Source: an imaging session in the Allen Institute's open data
# Seven tenths of a millimetre: one step of a water spout changes which motor cortex cells take part in a drink

In this session a mouse pulled a water spout towards its mouth with the activity of one neuron. It succeeded from the first trial and never got better, so the recording says little about learning. It holds an accidental experiment instead. Nine motor steps brought the spout far enough to earn water, but on two thirds of rewarded trials a tenth slipped in before the rewarded lick. The same reward was therefore served at two distances, about 0.7 mm apart.

Seventeen of the 26 other cells recorded told the two apart, eight of them strongly. Some fired hardest for the far spout, while others fired almost only for the near one. Some still differed five seconds later, after the last tongue contact. Activity that looks like a single "reward response" in an average depended, in these cells, on the physical business of getting the water.

## The circuit and the task

The cells lie 125 µm deep in primary motor cortex, in the upper part of layer 2/3. Excitatory neurons in this layer combine input from sensory cortex and thalamus, and pass it to one another and to the deeper neurons that send commands out of cortex. Motor cortex is known to help aim the tongue. In its tongue and jaw region, neurons encode lick direction and are needed for licks to the opposite side (Neuron, 2019; PMC6859494). Whether the present field overlaps that region is not established.

The mouse, a four-month-old male, expressed the calcium indicator GCaMP6s in excitatory neurons. Twenty-seven hand-picked cells were followed at 19 frames per second, through almost four minutes of rest and then 97 trials in 18 minutes. Signals are given as ΔF/F, where 1 means a doubling of resting fluorescence. "Firing" is inferred from that signal by allowing for the indicator's slow decay. Fractions describe these chosen cells, not the layer as a whole.

Each trial began with the spout withdrawing and a tone sounding. Whenever one cell, the conditioned neuron, brightened past a fixed threshold, the spout advanced in 0.68 mm steps, faster for a brighter signal. If it covered 6 mm within 10 s, the next lick released water and stopped the motor. A pause followed, typically 6.5 s from the water, and it could not end until the conditioned neuron was quiet. The pause also contained a command for 1 to 4 s of blue light, longer when the preceding trial had been slow or missed. This left no convincing mark on the cells, and the light may not have been on.

In published work on this task, mice improve within tens of trials, and the conditioned neuron gains more activity than its neighbours (Daie and colleagues, 2026 preprint; PMC12991118). All measurements below come from this one session in one mouse.

## 1. The conditioned neuron already had a useful place in the trial

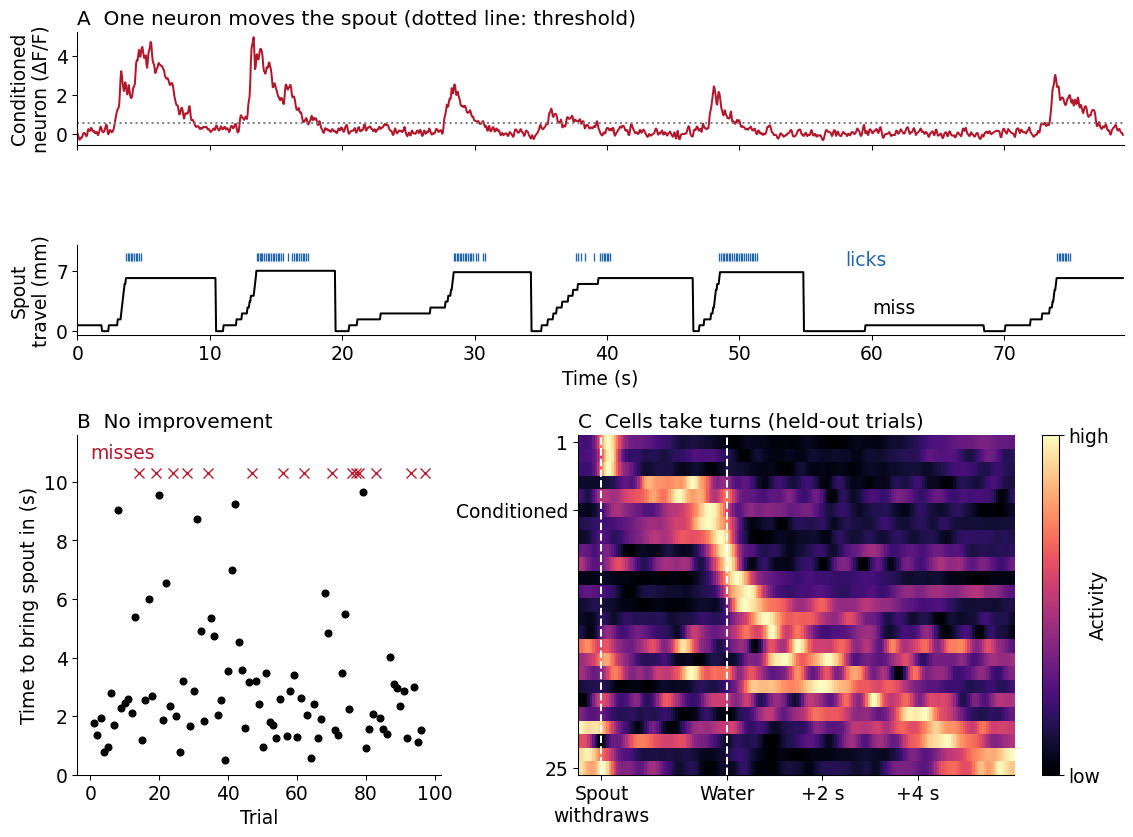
The mouse won its first 13 trials and 82 of 97 overall, bringing the spout in after a median of 2.4 s on successful trials (panels A and B). Steps followed the conditioned neuron's signal within about 0.1 s. Trials did not get faster (rank correlation with trial number, 0.03), and the neuron's activity before reward did not grow. Success slipped from 88% in the first quarter to 75% in the last, a drop within chance. The cell's resting brightness also faded by 12%, which would have made the fixed threshold harder to reach.

The neuron was active twice as often in the task as at rest, and its bursts were well timed. Only 40% of its firing fell in the 37% of the session when it could move the spout, yet it finished 57% of trials within 3 s. The same activity, replayed from random quiet moments, would have finished about 25% that quickly, and its resting activity only 13%.

It was one member of a repeating sequence (panel C, with trials stretched to a common length). Twenty-five of the 27 cells were tied to the trial cycle more tightly than time-shifted copies of their own activity. They took turns through withdrawal, approach, drinking and the pause. Each cell's pattern was much the same in the two halves of the session (median correlation 0.89). The likeliest reading is that the mouse already had a routine that happened to recruit this neuron, leaving little pressure to change. Its earlier training is not documented here.

## 2. One extra step turned a brief drink into a long one

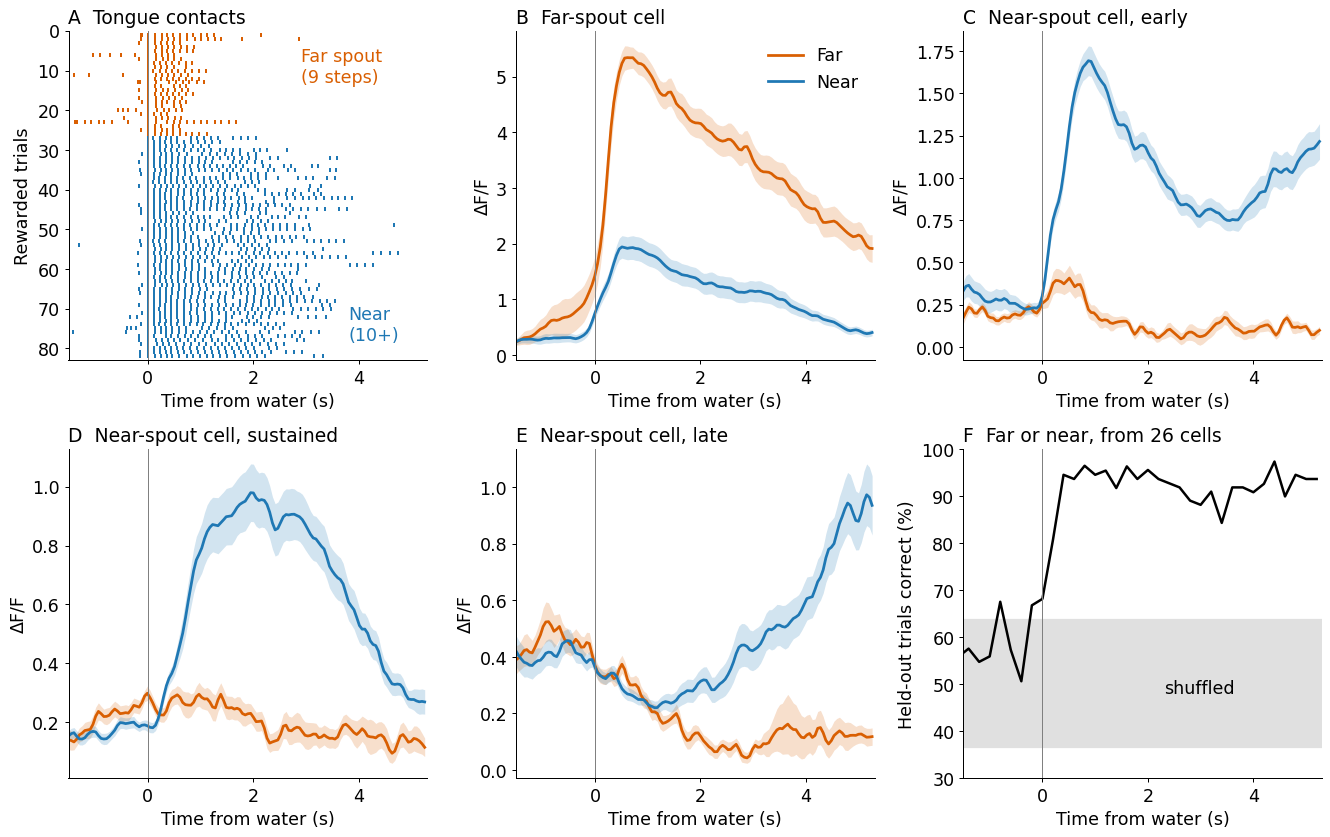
On 26 rewarded trials the spout stopped after nine steps, the "far" position. On 56 it took ten or more, which by the motor's settings put it 0.7 to 0.8 mm closer, the "near" position. The conditioned neuron helped decide which. Its signal just before arrival was 2.3 ΔF/F on near trials and 1.5 on far ones, so the motor was running faster. The rewarded lick also came about 40 ms later on near trials, leaving time for another step.

The valve opened for the same time in both cases, but the tongue behaved very differently (panel A). At the near spout it made a median of 21 contacts over 2.9 s. At the far spout it made 7 over 0.75 s. Contact ended within 1.5 s on 23 of 26 far trials and on only 2 of 56 near trials. The gap was just as wide between trials matched for burst size.

Far contacts also grew briefer as the bout went on. By the fifth lick they lasted 39 ms, against 55 ms at the near spout. This suggests that the far position lay at the edge of comfortable reach. The mouse may have given up, or it may have kept licking and fallen short, since the sensor records only touches. Either way, the size of one neuron's burst influenced what sort of drink followed.

## 3. The population split within half a second and stayed split

Seventeen of the 26 other cells distinguished far from near at some time after the water, allowing for the number of cells tested. Eight preferred far, seven preferred near, and two changed preference over time. The difference exceeded 0.5 ΔF/F in eight cells. In most of the rest it was 0.2 or less, small enough for stray light from neighbours to contribute.

The clearest far cell reached 5.2 ΔF/F at the far spout and 1.9 at the near one (panel B). An early near cell did the opposite, with 0.35 for far and 1.5 for near (panel C). A second near cell stayed active throughout the long drink and barely responded at the far spout (panel D).

The early differences cannot be put down simply to one bout lasting longer. At least six cells already differed in the first half second, when the tongue was touching the spout at similar rates in both cases (4.4 and 5.0 contacts). By 0.4 s, the population identified the spout's position on held-out trials with 95% accuracy, where chance is 50% (panel F). Before the water, accuracy never exceeded 68%.

The split also outlasted the contacts. One cell became active mainly after a near drink, reaching 0.90 ΔF/F at about five seconds, against 0.12 after a far drink (panel E). The early near cell had a second wave at the same time. With the indicator's afterglow discounted, accuracy was still 94% between four and five seconds. It fell to 54% a second into the next trial, whose speed was unaffected.

This late signal need not be a memory, because the spout stayed where it had stopped. The cells could be reporting its continued presence near the face, or different mouth movements after a fuller drink.

Several duller explanations fit poorly. Brain displacement, measured about once a second, did not differ between far and near trials. A shared background glow would not push cells in opposite directions. Sixteen of the 17 cells kept their difference after allowing for the conditioned neuron's burst, trial speed, time in the session and brain motion. The apparatus also supplied its own control. Steps beyond the tenth ran into the end stop and added less than 0.2 mm, and no cell reliably distinguished those trials from ten-step trials. Distance seems to have mattered more than the number of steps commanded.

## 4. Dry licks separated reach cells from drinking cells

On six occasions the mouse began licking well before any water, with the spout still one or two steps short of the rewarded zone. These were presumably the longest reaches of the session.

Two far-preferring cells fired on all six. The clearest far cell rose by 4.3 ΔF/F, about as much as for water at the far spout, so it needed no reward. The other was graded by distance. It rose by 0.3 at the near spout, 0.7 at the far spout and 2.7 for the dry reaches.

Four near-preferring cells showed the reverse order. In about the first second they rose by 0.4 to 2.2 for water at the near spout, and by 0.2 or less for dry licks. One of them did not need water, however. It rose by about 1.4 at the end of both bouts that never earned any.

A plausible account is that the reach cells accompany a long, effortful protrusion, while the drinking cells accompany lapping, swallowing or other mouth movements. This is a guess from six events, and water and distance were never varied independently. There was no sign that the two groups directly suppress each other. The clearest far and early near cells were anticorrelated across all rewards (−0.51), but not among trials at the same distance (0.25 for far, −0.04 for near). Different inputs to the two cells would be enough to explain their opposition.

## 5. Some apparent partners of the conditioned neuron were following the spout

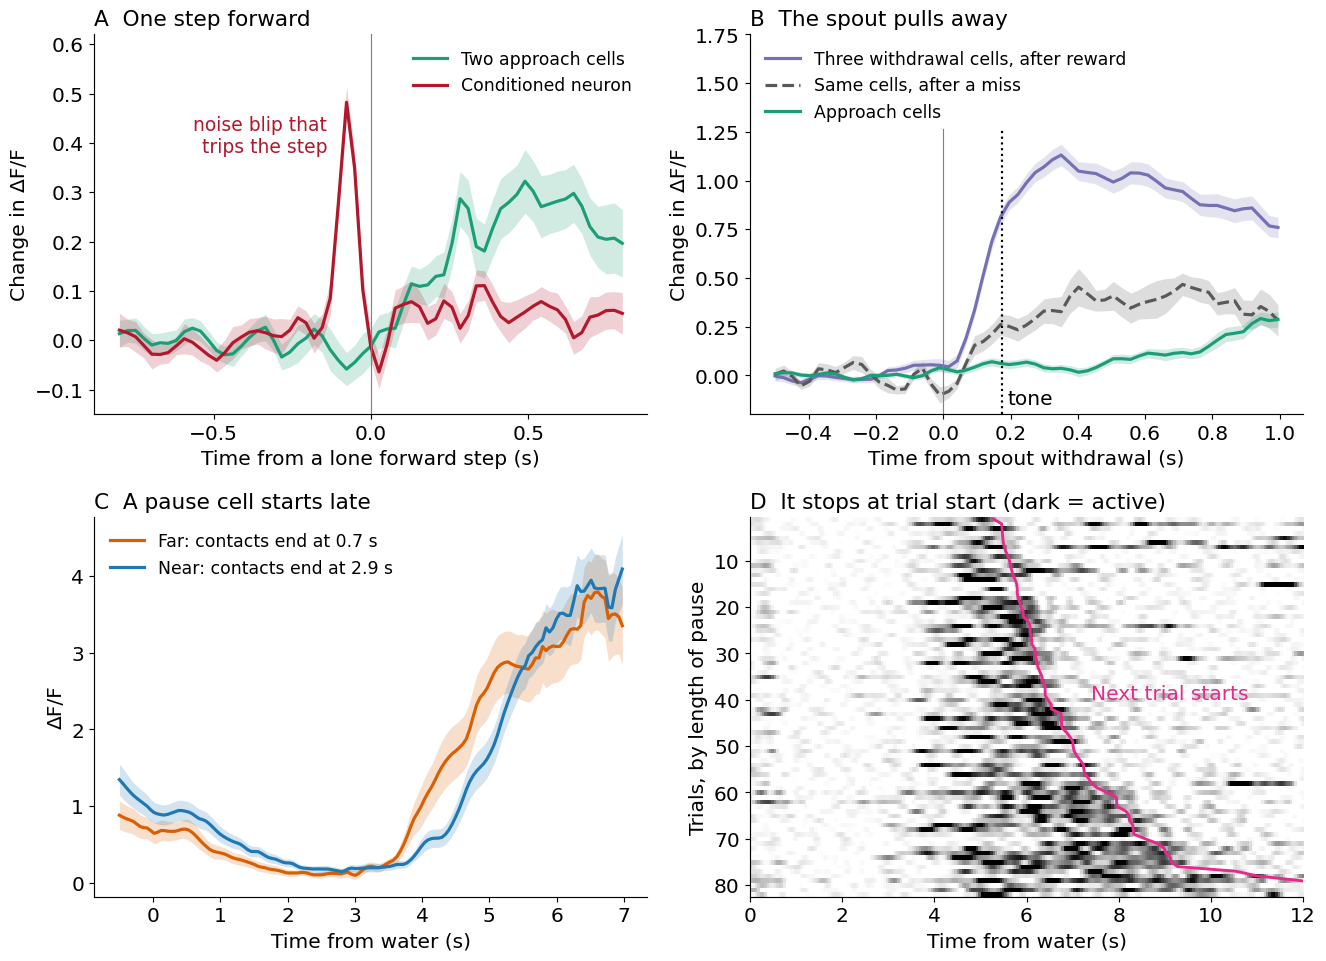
Two approach cells became active alongside the conditioned neuron as the spout came in. They might have been taken for part of an ensemble that generates the command. A second accident argues otherwise.

On 36 occasions the spout made a lone step. These steps followed, on average, a flicker in the conditioned neuron's signal about one frame long, far too brief for a real calcium transient. In effect, measurement noise gave the spout an unannounced nudge. Both approach cells were flat beforehand and rose afterwards, by 0.23 and 0.27 ΔF/F, reaching half height in about 0.2 s (panel A). The typical cell did not change, and flickers that moved nothing drew no response.

When the conditioned neuron burst during trials, the approach cells rose by 0.7 to 0.8. They rose by about 0.2 or less with its bursts at rest, and hardly at all with its bursts in the pause, when the spout was parked. Their partnership with it therefore probably ran mostly through the outside world: the neuron moved the spout, and the spout drove them. They were selective, too, hardly responding (about 0.05) to the much larger backward movement at the start of a trial.

Three other cells fired at that withdrawal, each on 89 to 96% of trials following a reward (panel B). They look like tone cells, but they had completed roughly half to three quarters of their rise when the tone began, 0.18 s after the withdrawal command. After a miss the tone was unchanged, but the spout usually had only a couple of steps to retreat. Their response then averaged 0.33 instead of 1.02, although lower alertness after misses could contribute. Two of them also responded weakly to forward steps.

Touch is a likely route for both groups, since the published apparatus signals spout position to the whiskers. Motor noise, or a quick movement made in reaction, would also fit.

## 6. Pause cells started late and stopped at the next trial

The most striking pause cell was silent during drinking and then switched on a median of 4.8 s after the water, in 72 of 82 pauses (panel C). It was only loosely tied to the last tongue contact. Contacts ended 2.2 s earlier on far trials, but the cell started only 0.6 s earlier. Its onset did not depend on the length of the light command.

Once on, it usually kept firing for as long as the pause lasted, and the start of the next trial shut it off (panel D). About a second after withdrawal, its firing was 87% lower than at the same time since water in pauses that were still running. Two other pause cells dropped by 83% or more. The strongest cell was mostly silent in the pauses after misses, but these typically lasted only 3.6 s, less than its usual delay.

Daie and colleagues found that activity before a trial behaves like motor preparation, predicting faster trials and growing with learning. The timing here fits that description, but the prediction was weak at best. The three cells' activity correlated with the next trial's duration at −0.09 to −0.20, depending on the window, and neither value was significant. It did not grow over the session. These cells may mark readiness, or simply the settled posture that follows swallowing. A hidden mouth movement lasting about four seconds would explain their delay without any internal timer.

## 7. After a miss, the conditioned neuron fired more around the next reward

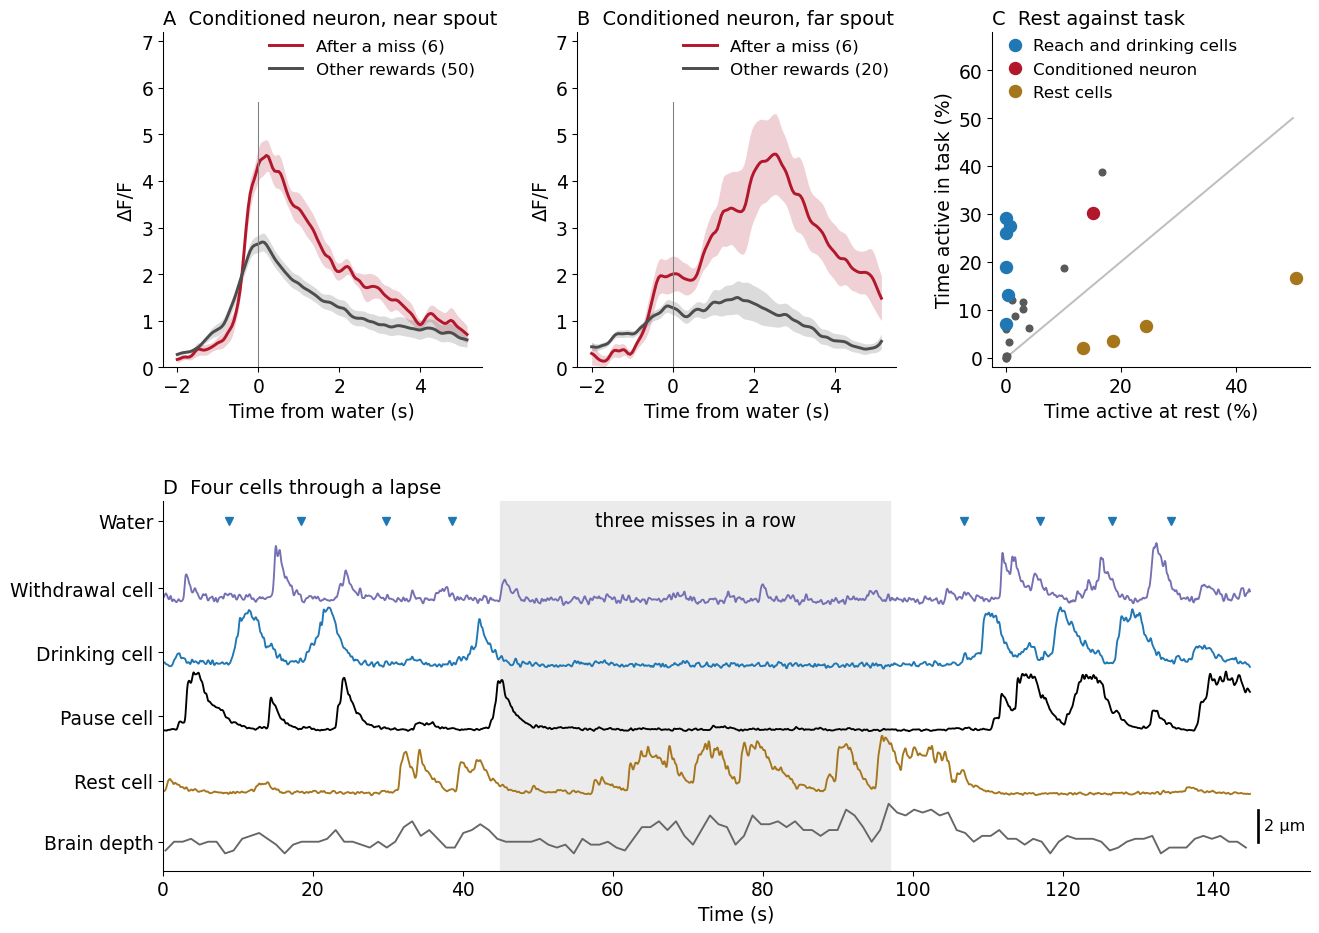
On the 12 rewards that directly followed a miss, the conditioned neuron averaged 3.1 ΔF/F between one and three seconds after the water, against 1.3 for the other 70. The effect appeared in both halves of the session, and no other cell's firing showed a reliable difference.

It took two forms. At the near spout the neuron gave a larger burst on arrival, 4.2 against 2.6, which then faded (panel A). At the far spout it fired again on five of six occasions, peaking about 2.5 s after the water (panel B).

The miss did not make the next trial faster (2.5 s, against 2.7 s after a success). The pause after these rewards was longer, 8.2 against 6.3 s, but the apparatus itself had lengthened the light command. The time spent waiting for the neuron to fall quiet did not reliably differ.

A larger response to a reward that ends a dry spell resembles a surprise signal, which could in principle help reinforce the responsible cell. A simpler possibility is that the mouse tried harder after failing, and tried again when the spout stopped short. In favour of that, the burst just before the water was already larger, and the later activity went with greater brain displacement, a sign of body movement. The effect of the miss shrank but remained when both were allowed for (p = 0.006). With 12 events, and no prior prediction, it needs replication.

## 8. Rest had its own cells

The six reach and drinking cells were almost silent at rest (panel C). They spent less than 1% of the time above twice their baseline brightness, compared with 7 to 29% during the task. Four other cells went the opposite way, active for 14 to 50% of rest and only 2 to 17% of the task.

One of these rest cells gradually came back, and was most active around the session's only run of three misses (panel D). Over those 52 s the spout moved just five steps and the tongue never touched it. The cell was active 63% of the time, against 5% in the session's first half and 24% in the remainder of the second. It fell silent as drinking resumed, so the mouse may have disengaged. Throughout the task, though, its signal tracked shifts in brain depth of a micrometre or two (correlation 0.6), so a change of posture is as plausible as a change of arousal.

## What the session suggests

Only one neuron was wired to the spout, but the spout's movements reached many of its neighbours. They responded to its approach, its departure and where it stopped. Through that external loop, a larger burst in one cell was followed by different activity in about two thirds of the others, in some for several seconds.

This matters for reading brain–computer interface experiments. If learning strengthens a conditioned neuron's bursts, the spout may stop closer, the animal may drink differently, and surrounding cells may change their "reward" and "pre-trial" activity without any change in their synapses. This session does not show that such an effect explains any published result. It suggests that less than a millimetre can be enough to produce one. Setting the spout's final position at random while filming the tongue would test the idea directly.

